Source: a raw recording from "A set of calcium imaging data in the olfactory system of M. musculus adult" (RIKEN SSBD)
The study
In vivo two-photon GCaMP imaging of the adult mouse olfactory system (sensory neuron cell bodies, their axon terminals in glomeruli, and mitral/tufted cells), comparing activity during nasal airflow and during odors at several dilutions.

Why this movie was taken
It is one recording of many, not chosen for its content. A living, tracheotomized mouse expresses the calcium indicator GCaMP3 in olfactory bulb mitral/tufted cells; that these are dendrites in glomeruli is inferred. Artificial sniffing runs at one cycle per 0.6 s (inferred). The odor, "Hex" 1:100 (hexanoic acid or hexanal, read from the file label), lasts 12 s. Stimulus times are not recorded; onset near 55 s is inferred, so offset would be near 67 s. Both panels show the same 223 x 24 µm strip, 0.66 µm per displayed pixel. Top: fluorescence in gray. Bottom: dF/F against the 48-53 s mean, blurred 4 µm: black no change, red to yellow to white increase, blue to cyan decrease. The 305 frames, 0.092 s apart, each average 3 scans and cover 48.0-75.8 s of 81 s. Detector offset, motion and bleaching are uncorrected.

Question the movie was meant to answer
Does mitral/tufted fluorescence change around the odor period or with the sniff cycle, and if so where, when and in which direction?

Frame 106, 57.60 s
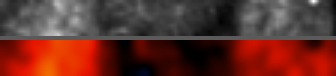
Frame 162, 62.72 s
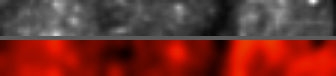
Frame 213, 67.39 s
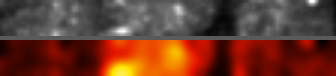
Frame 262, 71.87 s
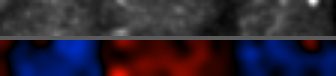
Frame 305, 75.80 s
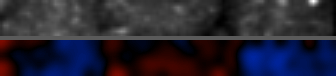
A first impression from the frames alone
Largest response of the middle tufts comes at the estimated odor offset and outlasts it by seconds. Frames: the middle tufts climb steeply from about 67.1 s, exceed 60% above baseline at 67.84-68.30 s, fall to half by about 69.6 s and are still raised at 71.87 s. Both neighbors lose drive as this starts. An odor-offset peak dominating a whole mitral/tufted glomerulus is not predicted by the background. Earlier notes say it recurs in three repeat trials. Inference: rebound or release from lateral inhibition, receptors unblocked as a high concentration falls, or lingering odor. The fade is too slow for GCaMP3 decay alone. Offset time is inferred, so the link to offset is circumstantial.

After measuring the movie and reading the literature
One odor relay surges when smell should stop
In a mouse given an odor for a stated 12 seconds, one small relay station in the brain's smell center brightened slowly and then surged about 12 seconds after the first response, in four of four recordings of the same spot; whether the end of the odor caused it was not tested.

The test that would settle this, changing the odor's duration, cannot be run here, and stimulus times were not recorded. What follows separates what is seen from what is inferred.

A glomerulus gathers the sensory axons of one receptor type and the dendrites of mitral/tufted cells that read them. This strip holds three. The left one answers the odor at once and adapts; the right one follows every sniff and rises moderately; the middle one hardly reacts at first.

Seen: the middle glomerulus stands at 6% at 56 s, ramps to 27% at 66 s, surges to 65% at 68.0 s, halves by 69.6 s and is 10% at 71.9 s. The slope breaks at 66.9 s. The surge is present in 4 of 4 movies, with breaks at 66.9-67.2 s, peaks of 53-69% and trial correlations of 0.94-0.96. That is one glomerulus four times. The image shifts sideways during the surge in some repeats, but shifting the baseline image by up to 3 px changes the region by under 1%. At the peak, 96-98% of its pixels rise by more than half, against 0-5% next door. Averaging, blur and excerpting do not explain it.

Two parts of the note need correction. The rise begins during odor in 4 of 4. Both neighbors fall as the surge starts in only 1 of 4: the right one holds until about 70 s in the other three.

Inferred: the surge comes 11.66-12.05 s after the first odor response, matching the stated 12-s exposure, so an offset response is likely (about 75%). A fixed delay from onset remains open.

Mechanism is untested. I favor release from restraint while odor is leaving the nose (about 40%). The middle glomerulus barely follows sniffs before odor, but does so in late odor in 4 of 4 trials and during the surge in 3 of 4; the right neighbor stays active in 3 of 4. Against this, one trial shows no sniff locking above control in the surge, the locking starts with the ramp and does not grow in proportion, and in the main movie the right neighbor falls at once. Rebound from inhibition is a live rival, although no suppression is visible during odor.

The dataset record is silent and the probable source paper was unreadable. The kind is known: a 2026 study of mitral/tufted dendrites found glomeruli active for seconds after odor and suggested release of inhibition, and an earlier one found offset responses in 2% of glomerular regions. Slow ramps occur in glutamate input, including to hexanoic acid. What remains is one well-repeated example combining ramp and surge.

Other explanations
Pure post-inhibitory rebound with odor gone (about 20%): FOR, abrupt slope change; the left falls clearly in 3 of 4. AGAINST, no suppression below baseline during odor in 4 of 4, though hidden inhibition on top of excitation is not excluded.
Fixed delay from onset (about 20%): FOR, ramp begins during odor in 4 of 4 and only one duration exists. AGAINST, only the match of the sharp break to the stated 12 s.
Delivery effect, such as a flow or pressure transient at valve closing, or a by-product exciting this receptor (about 17%): FOR, stimulus unrecorded. AGAINST, this glomerulus barely follows sniff airflow before odor. Lingering odor alone predicts decline, not a surge.
Focus change, motion, splice, spill (about 3%): shift simulation, pixel fractions and gap subtraction argue against it. A calcium-independent dye was not recorded, so a local focus change is not formally excluded.
Slow GCaMP3 decay can stretch the tail but not make the rise.

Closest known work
NEAREST: PMC13066794 (opened; iScience 2026): two-photon imaging of mitral/tufted dendrites in mouse glomeruli; distinct sets respond at odor onset and offset, patterns anticorrelated, lasting seconds; release of inhibition proposed. Same: cell class, structure, post-odor activity lasting seconds. Differs: GCaMP6f, 5-s odors, other odors, population statistics. Left as new: only a described example, one glomerulus in 4 trials with ramp, then surge, with sniff locking from the ramp on.
PMC3578271 (opened): OFF responses in 3% of responding juxtaglomerular cells and 2% of 91 glomerular regions; varied duration proved offset in a cell. Differs: dye-loaded, typically 2-s odors.
PMC8059884 (opened): slow facilitating glutamate rises, including to hexanoic acid; higher concentration adapts strong glomeruli and recruits slowly rising weak ones. Resembles the ramp; no offset surge in passages read.
PMC4219419 (opened): mitral cells occasionally show OFF responses; none in almost 1000 external tufted cell-odor pairs.
PMC7335155 (opened): antagonism in sensory neurons with mixtures; no offset match.
PMC5890244, PMC8275716, PMC4585128, PMC6306510, PMC10157098 (opened): nothing matching in passages read.

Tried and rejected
Withdrawn from my first draft: that sniff locking occurs only with the surge and vanishes after 70 s. A check, with off-frequency controls, shows it already in late odor (4 of 4) and still above control after 70 s in 3 of 4; pre-odor modulation is small but above control in 2 of 3 main-movie windows. Also withdrawn: that image shift is always steady through the surge.
Rejected: 'both neighbors lose drive' as a rule (1 of 4).
Could processing have made it? Not likely. Each frame averages 3 scans (0.09 s) and the color panel is blurred 4 um; both are far finer than a seconds-long, 55-um-wide rise, and the surge is in the gray panel too, without dF/F. The baseline choice (48-53 s) and detector offset affect percentages, not timing. The excerpt (48.0-75.8 of 81 s) and 24-um-high strip hide the rest of the glomerulus and any later activity. Raw scans were not available.
A single-exponential decay fit was unstable in _4 (tau 3.9 s, negative floor), so half-times are used.

